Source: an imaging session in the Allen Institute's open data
# A hundred motor cortex cells share one lever, and the most influential bursts earlier during a brief run of fast trials

In this session a mouse moved a water spout with a weighted vote of its own neurons. About half of the 100 cells being watched pushed the spout forward when they were active, and about a fifth held it back. The best solution would have been to raise the first group and quieten the second. The circuit did something cruder. As fast trials became more common, one strongly weighted cell began to burst closer to the start of the trial, while for most cells the gains and losses cancelled.

The improvement was modest and lasted about five minutes. Then performance collapsed, and a group of cells that had been active throughout the task sank back towards their resting level. Along the way, another cell that had been almost silent switched on for 85 seconds. The rest of the population offset its push, and it switched off again.

## The circuit and the task

The upper layers of motor cortex combine sensory and thalamic input with dense local excitation, and drive the deeper cells that project out of cortex. A brain-computer interface lets an experimenter decide which of these cells matter for reward. In the usual version of this task a single neuron controls the spout. Mice raise its activity within minutes, while most of its neighbours change little (Daie and colleagues, bioRxiv, 2026). With many cells in control, the circuit faces a harder problem, because one reward says little about which cells earned it.

The animal was a head-fixed, wild-type female nearly seven months old. Calcium signals were imaged 30 times a second, 125 µm deep in primary motor cortex, in upper layer 2/3. The experimenter chose the cells, their types are unknown, and their signals include some light from surrounding tissue. Activity is given as ΔF/F, the rise in fluorescence above a cell's baseline, so 100% is a doubling.

Each trial began with the spout withdrawing, followed 0.18 s later by a tone. The cells then had 10 s to advance the spout 6 mm, in eleven steps, which came faster the further their vote rose above a threshold. If they succeeded, the next lick released water, and the next trial waited until the vote had subsided. Licks registered only on contact, which required the spout to be about halfway in.

Three minutes of rest were recorded about a quarter of an hour before the main block. The first few trials ran with a very low threshold, which was evidently raised 2.4 minutes into that block. The findings concern the following 73 trials, which took 13 minutes and yielded 56 rewards. All measurements come from this one session in one mouse.

## The spout obeyed a vote that resting activity rarely won

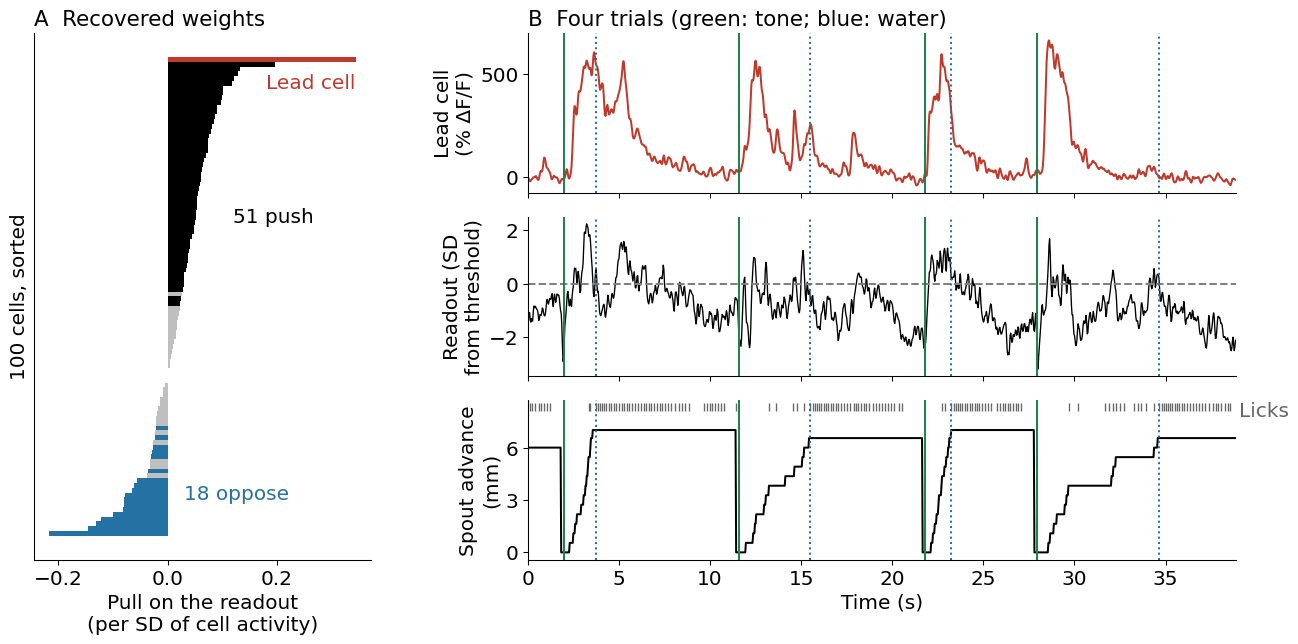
The weights were not stored with the recording, but they can be recovered from pulses the rig logged whenever the vote was above threshold. A weighted sum of the cells, called the readout here, separated moments with a pulse from moments without one with a score of 0.97 on held-out data, where 0.5 is chance and 1 is perfect. The best single cell scored 0.68 and the plain population average 0.74. Fifty-one cells had clearly positive weights and 18 clearly negative ones. The two halves of the session gave nearly the same weights (correlation 0.93).

Influence was uneven. One cell combined a large positive weight with bursts that typically reached about 400% ΔF/F. This lead cell accounted for 21% of the readout's variance, against 6% for the runner-up.

At the threshold the experimenter settled on, resting activity would have earned almost nothing. The readout was above it 2.5% of the time at rest and 18% of the time during the task. Replayed through the recovered rule, rest gives about three of the eleven required steps in 10 s. Yet the mouse succeeded on 13 of its first 15 trials. The largest gain therefore came with entering the task, and it needed no tuning, since shuffled weights gave the same average rise. Probably an alert, thirsty animal simply drives most of these cells harder, and most weights were positive.

## The lead cell's bursts moved towards the tone

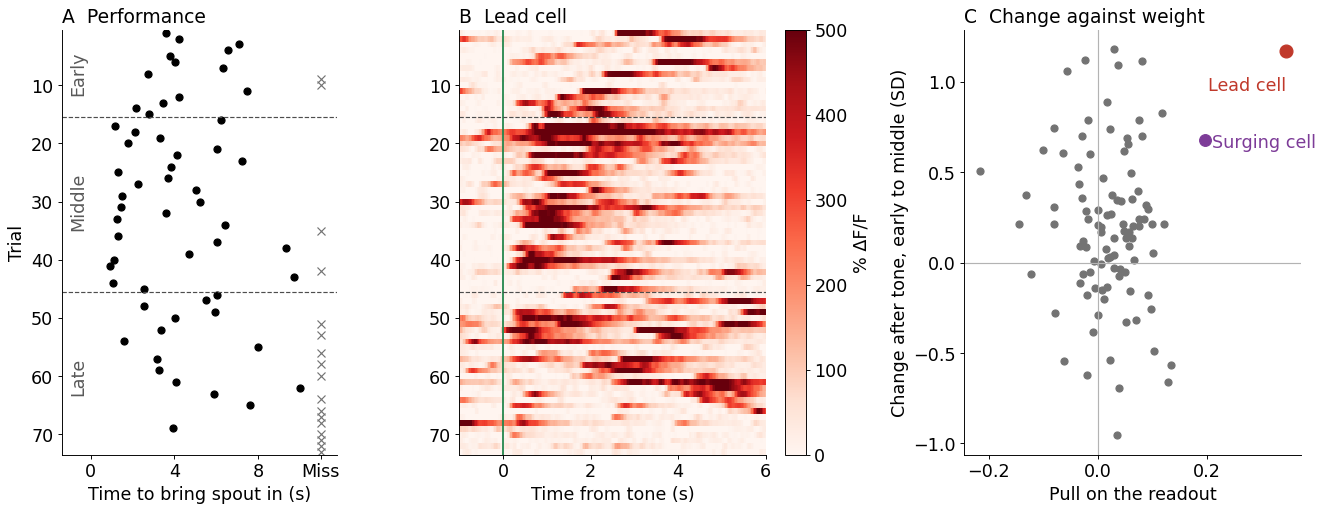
Performance passed through three phases, with boundaries drawn by eye. Fast trials, in which the spout arrived within 2.5 s, made up 1 of the early 15 trials, 12 of the middle 30, and 1 of the late 28. That clustering is unlikely in shuffled trials, even allowing for the free choice of boundaries (p = 0.007), though the rise alone is less secure (p = 0.03). The gain was patchy. Median completion time fell only from 4.2 to 3.6 s between the early and middle phases, which was not significant.

The lead cell changed mainly its timing. Its first burst came a median of 1.8 s after the tone in the early phase and 0.8 s after it in the middle phase. Its activity from 0.3 to 1.3 s after the tone tripled, from 73% to 228% ΔF/F. Its bursts grew no larger, peaking at 435% and then 397%, and their rate rose only from 7 to 9 per minute.

Over the same interval, the readout just after the tone rose by about half a standard deviation, though with wide uncertainty. That was the balance of gains totalling 1.5 and losses totalling 1.0. The lead cell's gain of 0.4 was three times the next largest, which came from the surging cell described below. The other 98 cells roughly cancelled. In all, 22 cells became more active after the tone and 7 less active, and 9 of the 22 had weights that leaned against the spout. Among those 98 cells, change was unrelated to weight (rank correlation −0.09).

Much of the change in the other cells was a slow shift, already present before the trial began. Some may be optical, because every step of the spout shook the image and faster trials brought earlier steps. The lead cell's change was specific to the start of the trial. It was barely sensitive to the shaking, although its earlier bursts cannot be separated from a small movement of the brain that also came earlier.

One possible mechanism is that the circuit learned when to launch activity it could already produce. Monkeys, too, learn such interfaces quickly when existing patterns of co-activity suffice, and struggle when new ones are needed (Sadtler and colleagues, 2014). Daie and colleagues found that local connections change in the single-neuron task. Nothing here can distinguish such plasticity from a change in incoming drive, and with one rise and fall, growing eagerness remains a rival to learning.

## The lead cell is part of a population burst that may accompany a movement

The lead cell did not fire alone. Seventy of its bursts occurred well away from any tone, and 53 of the other 99 cells reliably rose with them. Among the cells least affected by shaking, 30 of 71 did so. Most of these bursts moved the spout, but the partners also rose, more weakly, when it stayed still. Twelve cells were already rising in the last 0.17 s before the lead cell's burst was detected. The population pattern resembled the one that followed the tone in the middle phase (correlation 0.48), although its rise after the tone had not grown significantly since the early phase.

After a burst the brain shifted in depth by about half a micrometre on average, which spout steps without a burst did not produce. A reasonable guess is that the bursts accompany a movement, such as a push or a change of posture, and that the mouse came to make it promptly. Body movements were not measured, so the act cannot be named.

Activity before a trial did not announce a good one. Once slow trends were set aside, the second before the spout withdrew predicted neither the lead cell's response nor the completion time on held-out trials (correlations 0.03 and 0.00). With 73 trials, most of which began only once the readout was quiet, a weak preparatory signal could have been missed.

## One cell surged for 85 seconds, and the others offset it

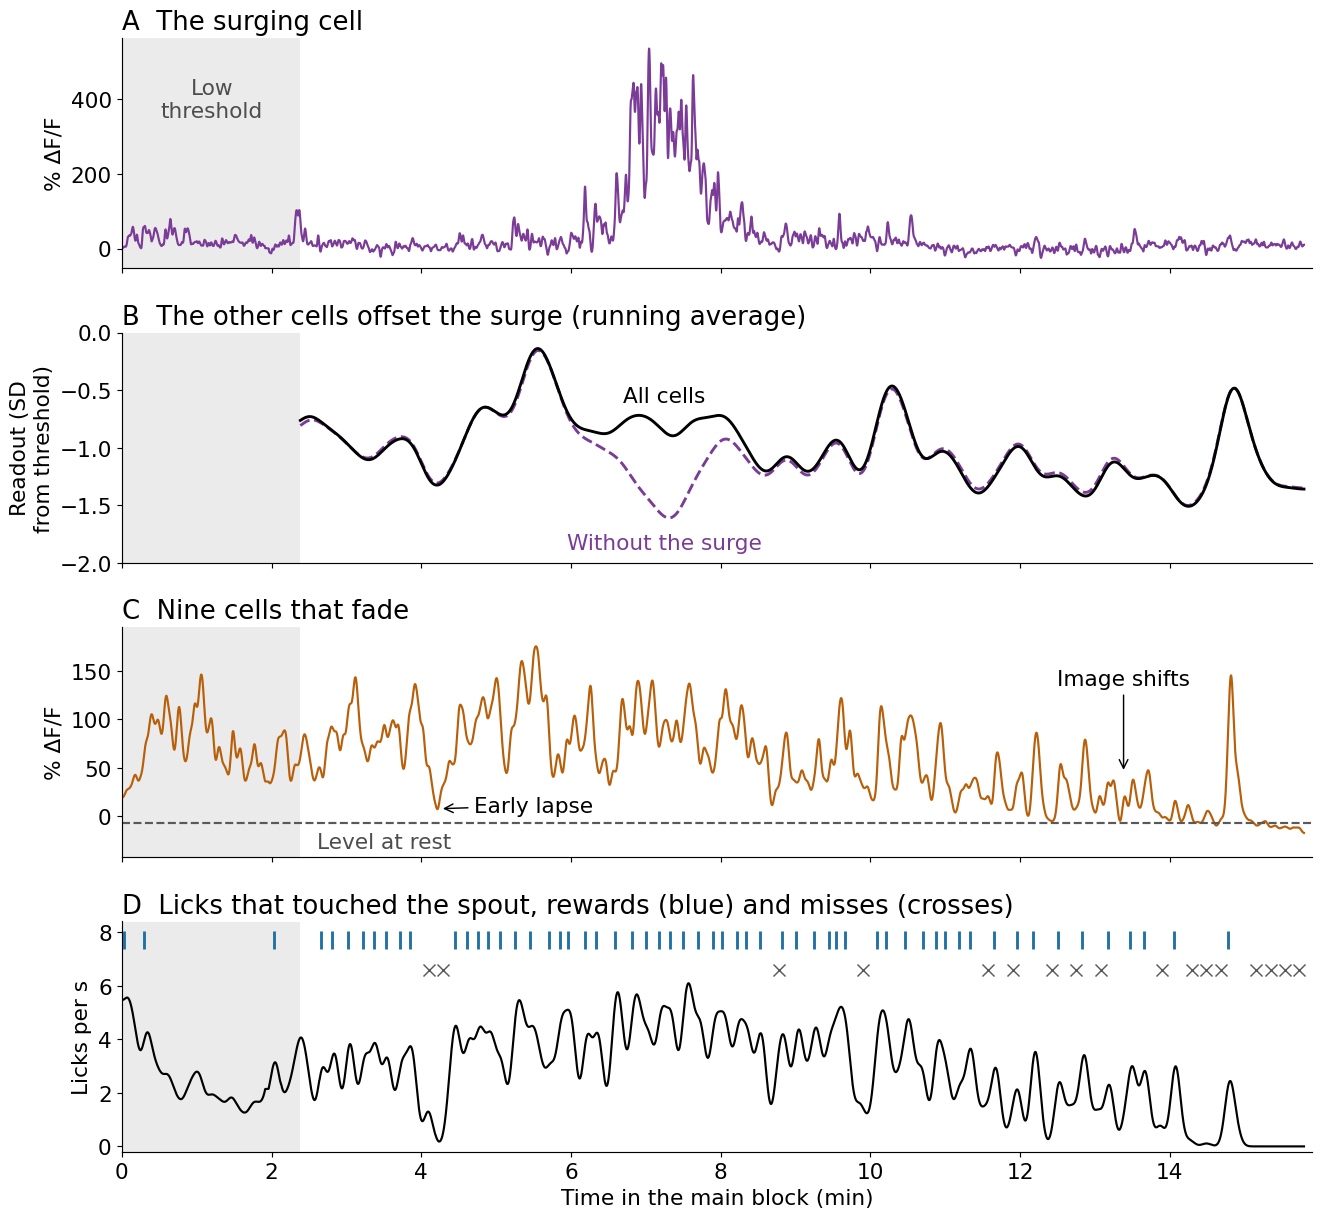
For the first six minutes of the block, one positively weighted cell stayed near baseline, averaging 17% ΔF/F. It then climbed and remained active for about 85 s, averaging 274% and fluctuating throughout. The episode ran across eight trial starts and the pauses between them. Afterwards the cell returned to an average of 11% and never surged again.

During the episode the readout was above threshold 22% of the time. With that one cell held at its usual level, the same recording gives 9%. Yet the mouse gained little. The readout was above threshold just as often in the rest of the middle phase, and rewards came at about five a minute in both. The surge added half a standard deviation to the vote, and the other cells together fell by almost the same amount. The mouse may have eased off when less effort was needed, or the two changes may have coincided by chance.

A focus change is an unlikely cause of the surge, since the brain sat at nearly the same position during the episode and in the 100 s that followed. Nor does the surge explain the middle phase as a whole. Eight of that phase's twelve fast trials fell outside it, and the lead cell responded just as strongly on the trials outside it.

The cause is unknown. It could be a spell of high intrinsic excitability, a sustained input, or a passing calcium overload in a stressed cell. Seven rewards arrived while it lasted and did not keep it going, but since they came no faster than usual, there may have been little to reinforce.

## Performance collapsed as sustained activity drained away

Success fell from 28 of 30 trials in the middle phase to 15 of 28 in the late phase, and to 5 of the last 14. While the approaching spout was within reach, licking dropped from 3.1 licks per second in the middle phase to 1.3 in those last 14 trials. The mouse still took the water, however, collecting all 15 late rewards within a third of a second.

The lead cell had not tired. It still burst about nine times a minute in the last 14 trials, but its first burst now came a median of 3.2 s after the tone. Its link to the start of the trial had weakened.

Meanwhile the background changed. The nine cells that fell furthest had averaged 83% ΔF/F while the mouse was working well, and they averaged 11% over the last 14 trials. They were singled out for that fall, so what they did at other times is more telling. During the earlier rest recording they sat at −6%. During a brief lapse early in the block, when the mouse missed two trials, they dropped to 23% and then recovered to 106%. Across all 100 cells, the late change resembled the difference between rest and a separate stretch of work (correlation 0.63). The circuit was moving back towards its resting state.

These cells were not simply following drinking. In waiting periods with no recorded lick for at least 2 s, their activity still declined, from 72% in the early phase to 55% in the middle phase and zero at the end. The decline held at equal times after a reward. Failing optics cannot easily explain it either. The typical cell's baseline dimmed by only 5%, and the last five rewards still drove the nine cells to 61%. The image jumped sideways by about 6 µm during the last 14 trials, but the nine cells had already averaged only 30% over the preceding part of the late phase.

Partial satiety is one guess and discouragement after misses is another, since neither thirst nor arousal was measured. A sustained input related to motivation may hold part of this circuit active and keep the tone effective. As that input wanes, an unchanged interface would become harder to drive.

## The first signal of each trial reports the departing spout

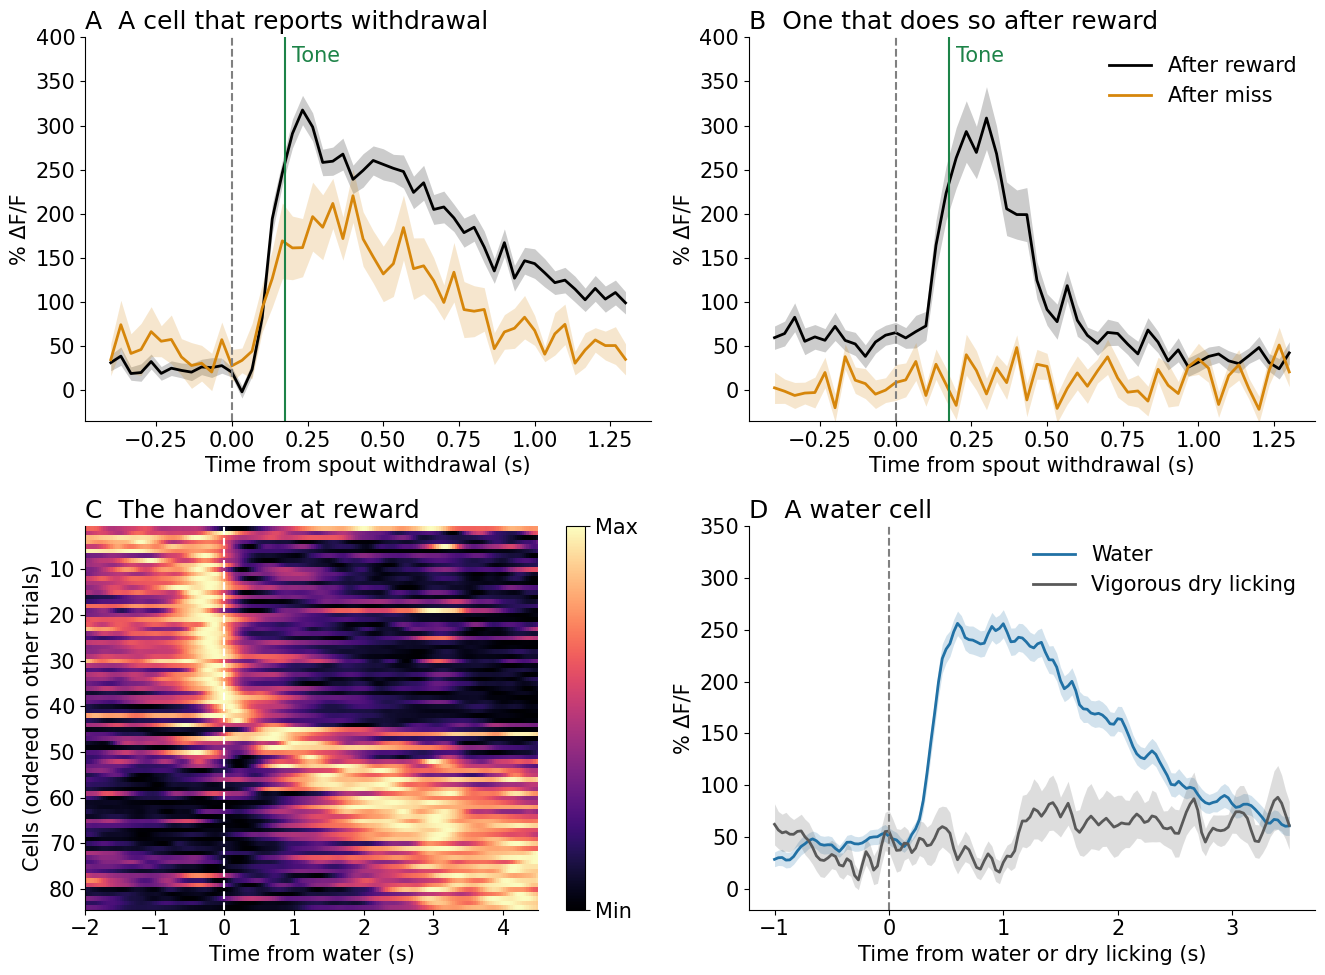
What looks like a response to the tone begins before the tone. One cell started to rise about 0.1 s after the spout was commanded to withdraw, and it responded on 66 of 73 trials. This response did not adapt. Following rewarded trials it averaged 212%, 224% and 211% ΔF/F in the three phases, so this input still reached motor cortex at full strength while performance collapsed.

A second cell was more selective. It rose by 173% when the spout withdrew after a reward and by only 6% after a miss. This resembles a memory of the last outcome, but there is a simpler reading. After a reward the spout starts beside the mouth and travels further, so the cell may sense it leaving the whiskers, lips or tongue, or may take part in the mouse's reaction. Neither cell carried much of the shaking artefact, and both responses lasted hundreds of milliseconds.

Both cells had negative weights. Together with a third, more motion-sensitive cell, they pulled the readout down by about 0.6 standard deviations as the trial opened, and a dip appeared on 62 of 73 trials. The circuit's quickest response thus worked briefly against the mouse. Useful drive came later, and with much more variable timing.

## Water brings a handover between two populations

Eighty-four of the 100 cells had a repeatable time course around reward, and their order of peaking held across separate sets of trials (rank correlation 0.83). About half peaked before the water or within half a second after it, and half later, during drinking. The early peaks are partly guaranteed, because high activity is what delivers the spout, and they also coincide with the strongest shaking. The later peaks come as the shaking dies away.

Water itself was clearly distinguished by few cells. Of 18 cells that rose between 0.5 and 1.5 s after delivery, two were significantly more active than during vigorous licking at a dry spout, and five when slower dry bouts were included. The sharpest switched on about 0.35 s after the valve opened and averaged 244% ΔF/F, against 47% during vigorous dry licking. It exceeded 100% on 53 of 56 rewards and on 2 of 14 such bouts. Dry licking was somewhat slower, at 5.7 against 7.9 licks per second, but that gap seems too small for so large a difference.

This cell's response grew slightly, from 210% in the early phase to 280% in the late phase, so it did not track the mouse's fading performance. Its delay suits fluid in the mouth or swallowing better than it suits the valve's click. Reward responses are known in several cell types of mouse motor cortex (Lee and colleagues, eLife, 2022). Here most of the activity just after reward could not be told apart from activity that goes with licking.

The 40 cells that most clearly preferred the spout's approach and the 26 that preferred drinking moved in opposition during the task (correlation −0.41), as their selection would favour. The opposition vanished once brain motion and shaking were allowed for, so it either follows the animal's movements or is partly optical. At rest the two groups rose and fell together (+0.37), but less than random groups of the same size (about +0.65), whose agreement may owe much to shared background fluorescence. The groups thus seem partly distinct even at rest, though there is no evidence here that they inhibit each other.

Other structure also carried over from rest. Pairs of cells that fluctuated together at rest tended to do so in the task, with a similarity of 0.33 that survived allowance for motion. Shuffled cell identities gave less than about 0.04, and the two halves of the short rest recording agreed at only 0.41. The task seems to work on a partly stable set of shared inputs and local connections, adding strong drives of its own.

## What the session suggests

Over 13 minutes, this patch of cortex showed no sign of working out a hundred individual weights. Its success went with a sustained working state, and its fastest trials with early bursts in one influential cell. One cell's response to the departing spout and another's to water held up while both of these came and went. A guess worth testing in other animals is that the first stage of learning a many-neuron interface is choosing when to use existing activity, and that tuning the cells one by one takes longer than this session allowed.

